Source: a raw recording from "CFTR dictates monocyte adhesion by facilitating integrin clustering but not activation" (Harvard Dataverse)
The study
The authors ask how CFTR, the protein mutated in cystic fibrosis, affects the adhesion of monocytes and the integrins they use for it. Flow-chamber recordings were made on three days, with or without the chemokine CCL2 and with 0, 10 or 50 uM CFTR inhibitor.

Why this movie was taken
It is one of many short fields recorded to compare adhesion between conditions. Here CCL2 is present and the monocytes were treated with 50 uM inhibitor (compound and timing not recorded); no addition during the movie is recorded. The paper describes a chamber coated with P-selectin and ICAM-1. The cells' source, shear stress, flow direction and time since perfusion began are not recorded. Single greyscale panel of transmitted light with DIC-like relief; nothing is fluorescently labelled, so integrins cannot be seen. 512 x 512 px, about 0.97 um per pixel (inferred); 30 raw frames 0.1 s apart, 0 to 2.9 s (rate inferred), fixed contrast, no registration or shading correction. 'Adherence' names the assay, not each cell's behaviour. Cell density differs between fields.

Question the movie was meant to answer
Under flow, with CCL2 and CFTR inhibitor, which monocytes stay in place and which move, and how do they move over these few seconds?

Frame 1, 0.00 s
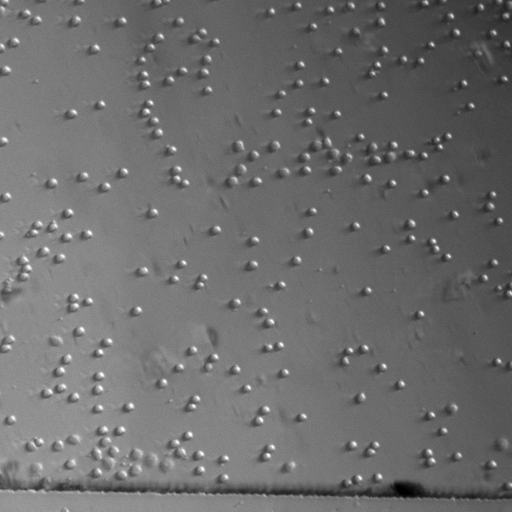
Monocytes are being filmed in a flow chamber that stands in for an inflamed vessel wall, with P-selectin and ICAM-1 replacing the endothelium. In other work, PSGL-1 on the monocyte forms brief bonds with P-selectin, so the cell tethers and rolls as bonds break behind it and form ahead. CCL2 acting through CCR2 then switches integrins such as LFA-1 and Mac-1 to a high-affinity state that grips ICAM-1 and can halt the cell. Here the monocytes had CFTR inhibitor as well as CCL2, so the test is whether that grip holds under flow; the integrins themselves are unlabelled.

The surface already carries about 200 monocytes, so capture came before recording. Most are round, roughly 10 µm across and strongly refractile, as expected of cells that have not spread. A minority, in the upper-middle cluster and near the chamber edge, look broader and flatter in relief, perhaps beginning to spread, or lying at a different focus. Many cells sit in pairs or curved strings, possibly because held cells catch or slow others, though uneven coating could do the same. The faint wisps lie on the same side of cells across the field at a regular spacing, so they are probably an optical ghost rather than membrane tethers. A single frame cannot separate arrested cells from slow rollers; displacement over the next seconds will.

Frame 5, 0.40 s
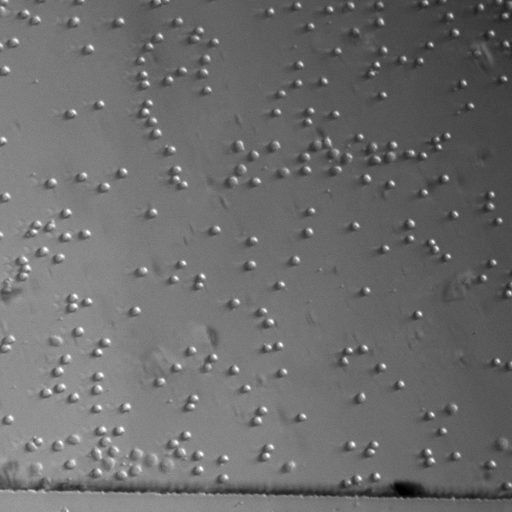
Many monocytes are rolling rather than firmly arrested: relative to the fixed surface marks, round cells creep the same way, roughly parallel to the chamber edge. Most advance only about 0.5 to 1.5 µm in 0.4 s. An isolated cell in the upper field goes furthest, about 6 µm, most of it between 0.2 and 0.4 s, and a few near the lower cluster cover about 3 µm.

A passenger shows how strongly adhesion brakes them. A small body, about half a monocyte wide, rests near the upstream border at 0.00 s, lets go within 0.1 s and streaks the same way at about 1.2 mm/s, until it reaches the upper cell of a mid-field pair at about 0.3 s. That confirms the flow direction, and means that even the fastest roller moves many times slower than the fluid just above it. Transient P-selectin bonds would explain the creep.

The broader, flatter cells in the upper-middle cluster and near the edge do not visibly move, consistent with spreading and a larger integrin–ICAM-1 contact. Unequal speeds among neighbours, even within pairs, suggest cell-by-cell differences in bonding. No monocyte clearly detaches.

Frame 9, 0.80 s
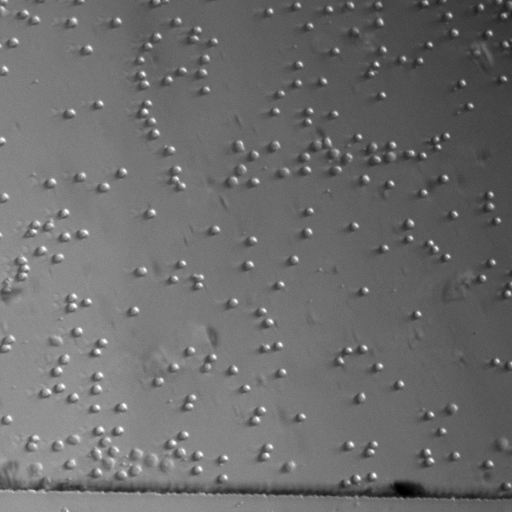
Rolling continues without a visible shift toward general arrest. Most round monocytes keep creeping the same way, by about 0.5 to 2 µm in 0.4 s. The fastest, including one above the lower-left cluster and one in the small arc right of centre, cover roughly 3 to 4 µm (about 8 to 11 µm/s). They do so unevenly: the arc cell makes about half its advance within 0.1 s, while the one near the lower-left cluster slows from about 1.3 to 0.3 µm per 0.1 s. That fits a few load-bearing P-selectin bonds breaking and being replaced irregularly.

The flattened cells stay fixed, but so do some round ones, even beside a creeping neighbour. Spreading is therefore not needed to hold a cell; a few high-affinity integrin bonds to ICAM-1 could do it, though very slow rolling would look the same over this interval.

Near the chamber edge, one cell begins to skirt a stationary partner, suggesting held cells can deflect rollers. Mid-field, the small body that arrived on the flow passes over the upper cell of the pair to its downstream side, making that cell look two-lobed; the monocyte itself advances nearly 2 µm and then almost stops, so the body may have nudged it. No monocyte clearly detaches. Without an untreated field, the inhibitor's role stays open.

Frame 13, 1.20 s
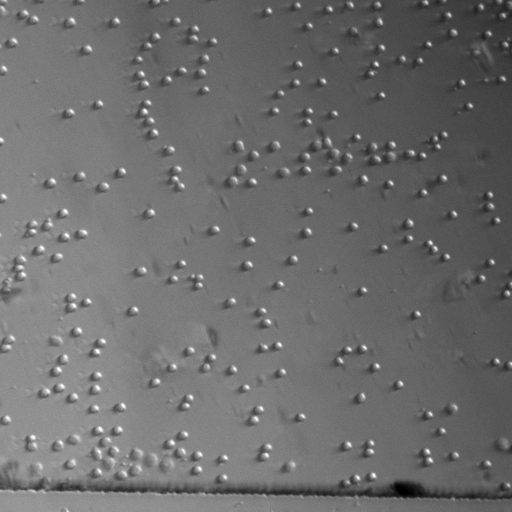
Rolling continues at much the same pace, so adhesion is still braking many monocytes without bringing the population to a halt. Most round cells creep 0.5 to 2 µm in 0.4 s; several, including some in the left-hand groups and one just upstream of the small arc right of centre, cover about 3 µm (roughly 7 to 8 µm/s). The fastest is the middle cell of a left-hand stack of three, which moves 5 to 6 µm, about half of it between 0.9 and 1.0 s, while the cells touching it advance about 1 µm. A bond or small cluster of bonds probably gave way and others caught the cell again.

The three cells of the small arc now move only about 0.5 to 1 µm, although one was among the fastest before. Such slowing fits stop-and-go rolling, in which a few extra bonds, P-selectin or integrin, briefly hold a cell, but the pause is too short to call arrest.

Near the chamber edge, the roller draws level with its stationary partner, so close contact alone did not stop it. Flattened cells remain fixed. From about 0.9 s, an unbound object too blurred to identify sweeps along that edge at nearly 2 mm/s and is not caught, which again shows how much slower the bound monocytes are. The small body now sits clear of the mid-field cell, on its downstream side.

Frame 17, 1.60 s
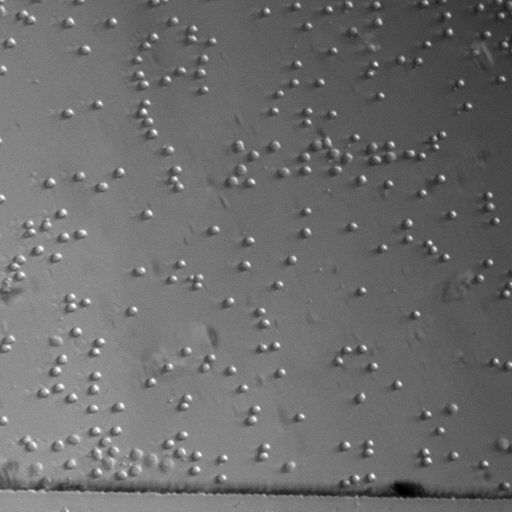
Adhesion still brakes most monocytes, but one in the upper right briefly escapes it. After creeping about 3 µm in 0.3 s, it leaps roughly 6 µm within the last 0.1 s and is smeared along the flow, so it was probably moving while the image was taken. That speed, about 60 µm/s, is still far below the free flow. In rolling neutrophils, the breaking of a load-bearing tether produces a forward microjump (PMC4928115), and something similar may have happened here. Full detachment is unconfirmed.

A few others pull away from slower neighbours. In the left-hand stack of three, the middle cell works its way out by about 4 µm more, while the cells on either side barely move. Near the chamber edge, the upper cell of a pair travels 4 to 5 µm (roughly 10 to 12 µm/s) past its stationary partner. Cells so close together probably feel similar flow, so the difference more likely reflects how many bonds each has with the surface, though contact with a neighbour could also matter.

A diagonal trio left of centre advances 3 to 4 µm, keeping its spacing fairly well, whereas the three-cell arc remains nearly still, lengthening its pause to about 0.8 s. Either integrin engagement or slow rolling could explain that hold. The flattened cells stay fixed.

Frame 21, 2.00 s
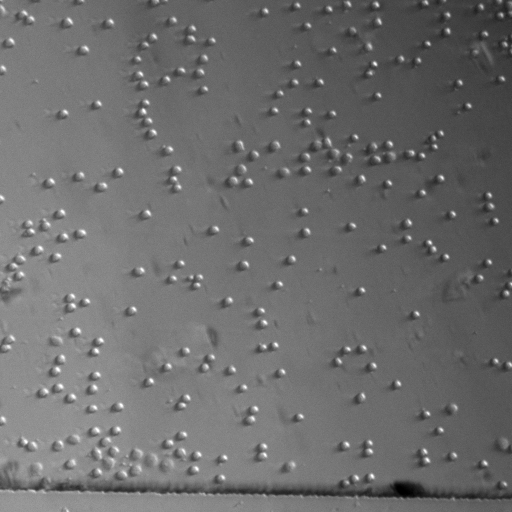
Braked rolling continues, and adhesion quickly recovers the monocyte that leapt in the upper right: it is round and sharp again within 0.1 s and then rolls on only about 1 to 2 µm. Its release was therefore brief, and new bonds, probably to P-selectin, caught it before the flow could carry it away.

Most round cells creep about 0.5 to 2 µm in 0.4 s. An isolated cell in the upper left goes furthest, about 5 µm (roughly 13 µm/s), half of it within 0.1 s, while the round cell beside it advances only about 1 µm. Near the lower-left chamber edge, the upper cell of a pair moves on about 3 µm as its partner stays put, which fits different numbers of P-selectin or integrin bonds under similar flow.

The diagonal trio slows to 1 to 2 µm, another sign of uneven rolling. In the small arc, one cell stays nearly still but another creeps about 1 µm and the third 0.6 to 0.8 µm, so this is slow rolling rather than a shared arrest. The flattened cells stay fixed.

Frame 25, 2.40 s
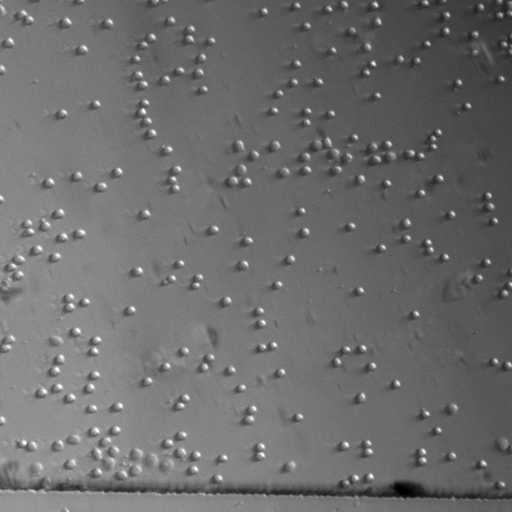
Adhesive braking continues: most round monocytes creep about 0.5 to 1.5 µm in 0.4 s, still without general arrest. The fastest, in the upper right, covers about 9 µm, nearly 7 µm of it between 2.2 and 2.3 s, and is then held again. The sprinter in the upper left slows to 1 to 2 µm. Leaps this abrupt, on an otherwise slow creep, fit the loss and regaining of one or a few load-bearing bonds or tethers. In the small arc, the three cells shift by about 0.4 to 0.9 µm each, consistent with slow rolling. The flattened cells stay fixed.

The small body leaves the downstream side of the mid-field pair, and what is probably the same body lodges on the downstream side of the next monocyte within 0.2 s, about 25 µm away. It had come in on the flow, so it is not a bleb of either cell; it may be a platelet, cell fragment or debris. Its speed of at least about 125 µm/s is far above any steady rolling. Its new position may be a sheltered wake or a sticky contact.

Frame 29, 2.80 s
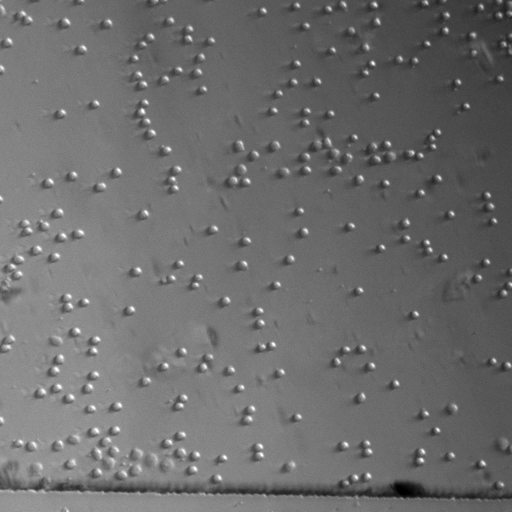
Rolling goes on under the same adhesive braking: most round monocytes creep about 0.5 to 1.5 µm in 0.4 s, and none clearly lets go. The largest advance, about 4 to 5 µm, belongs to a cell in the sparse group left of the mid-field. It advances about 1 µm in 0.2 s, then jumps 2 to 3 µm within 0.1 s. A jerk like that is what I would expect when a load-bearing bond or small cluster breaks and the cell is caught again downstream, probably by P-selectin. Its neighbours move only about 0.5 to 1 µm, so a general surge in flow is unlikely.

In an upper-field pair, the lower monocyte earlier carried a small lobe on its trailing side; a similar lobe now appears on its leading side. If it is the same lobe, the cell has turned over as it advanced, the movement expected of true rolling.

The small arc's cells shift by no more than about 0.5 µm here, but their steps have added up to about 2 to 3 µm since 0.8 s, so they are rolling very slowly rather than arrested. The flattened cells stay fixed.

The small body remains on the downstream side of its monocyte, so it is held there by contact or shelter. Rollers and stationary cells still coexist under CCL2 plus inhibitor; attributing that mix to CFTR needs the untreated fields.

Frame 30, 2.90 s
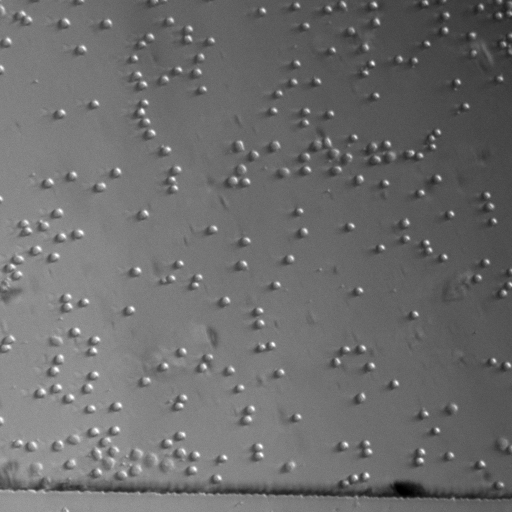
The monocytes remain under adhesive braking, with little visible change in this last 0.1 s. Most round cells hold position or advance by less than about 0.5 µm in the established direction; one beside the chamber edge slips furthest, about 1.5 µm. None detaches, and the cell in the sparse group that lurched earlier stays held, so its release was brief. The flattened cells stay in place, the small arc does not visibly advance, and the small body is still lodged beside its monocyte.

Over the 2.9 s, flattened cells and some round ones hold to within about 0.5 µm while most others roll unevenly, and the population shows no clear drift toward arrest or release. Turnover of P-selectin bonds probably sustains the rolling, while integrin–ICAM-1 bonds may anchor the steadier cells. So adhesion persists with CCL2 and the inhibitor present, but this field alone cannot show whether blocking CFTR weakened integrin activation or clustering. Some rollers are so slow that they look arrested for a second or more, as the arc did.

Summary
Monocytes are held on a P-selectin and ICAM-1 surface under flow. In other work, short P-selectin–PSGL-1 bonds support rolling, and chemokine-activated integrins can grip ICAM-1 and stop the cell. From 0 to 2.9 s, most round monocytes crept downstream, typically by 4 to 12 µm (median about 7 µm, or 2.3 µm/s). Unbound material passed at 1 to 2 mm/s, so adhesion slowed them several hundredfold. The fastest covered about 20 µm, including leaps of 6 to 7 µm within 0.1 s in the upper right, at 1.6 and 2.3 s, each ending in recapture. Such stop-and-go motion fits bonds breaking and reforming. Flattened monocytes, and some round ones, stayed fixed. Near the chamber edge, one monocyte skirted and passed its fixed partner. The small arc paused but kept creeping, by 2 to 3 µm from 0.8 s to the end. No monocyte clearly detached, and the population did not drift toward arrest.

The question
Largely answered for this field. About 40 of some 200 monocytes (19%) stay put, nearly all to within 0.5 µm: the flattened ones in the upper-middle cluster and near the edge, and some round ones, such as the top cell of the three-cell string left of that cluster, whose lowest member moves about 11 µm. Few cells lie between these and the rollers, most of which travel over 3 µm, so the two groups are distinct, although rolling slower than about 0.2 µm/s would still pass as arrest. Fields of the same day suggest what CCL2 and the inhibitor do: 2 and 8% of cells stayed within 1.5 µm without CCL2, 90 and 93% with CCL2 alone, and 77% in another field with CCL2 plus inhibitor. Arrest is thus rarer here than with CCL2 alone, as expected if CFTR supports integrin grip; in other work, CFTR-deficient monocytes activate integrins but fail to cluster them (PMC13685610). The two inhibitor fields differ too much, and perfusion times are unknown, so this is a hint rather than proof.

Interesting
First, the leaps resemble the microjumps of neutrophils rolling on P-selectin, which follow the breaking of single load-bearing tethers (PMC4928115). The leaps are clear, but tethers are not visible here: the wisps beside cells also accompany stationary ones and are probably an optical ghost. A membrane dye with side-view or TIRF imaging would test this.

Second, the flattened, fixed monocytes are grouped rather than scattered. Local coating, weaker shear near the side wall or earlier capture could favour spreading. The grouping is clear, but the cause is a guess; mapping ICAM-1 and shear, and tracking cells from first capture, would separate these.

Third, a small body hopped between adherent cells. It let go near the upstream border by 0.1 s, flew about 280 µm to the mid-field pair by about 0.3 s, and after 2.0 s moved about 25 µm to the downstream side of the next monocyte. It could be a platelet or cell fragment that sticks to monocytes, or just debris in sheltered wakes. I am fairly sure it is the same object and unsure of its identity; CD41 labelling and faster imaging would help.

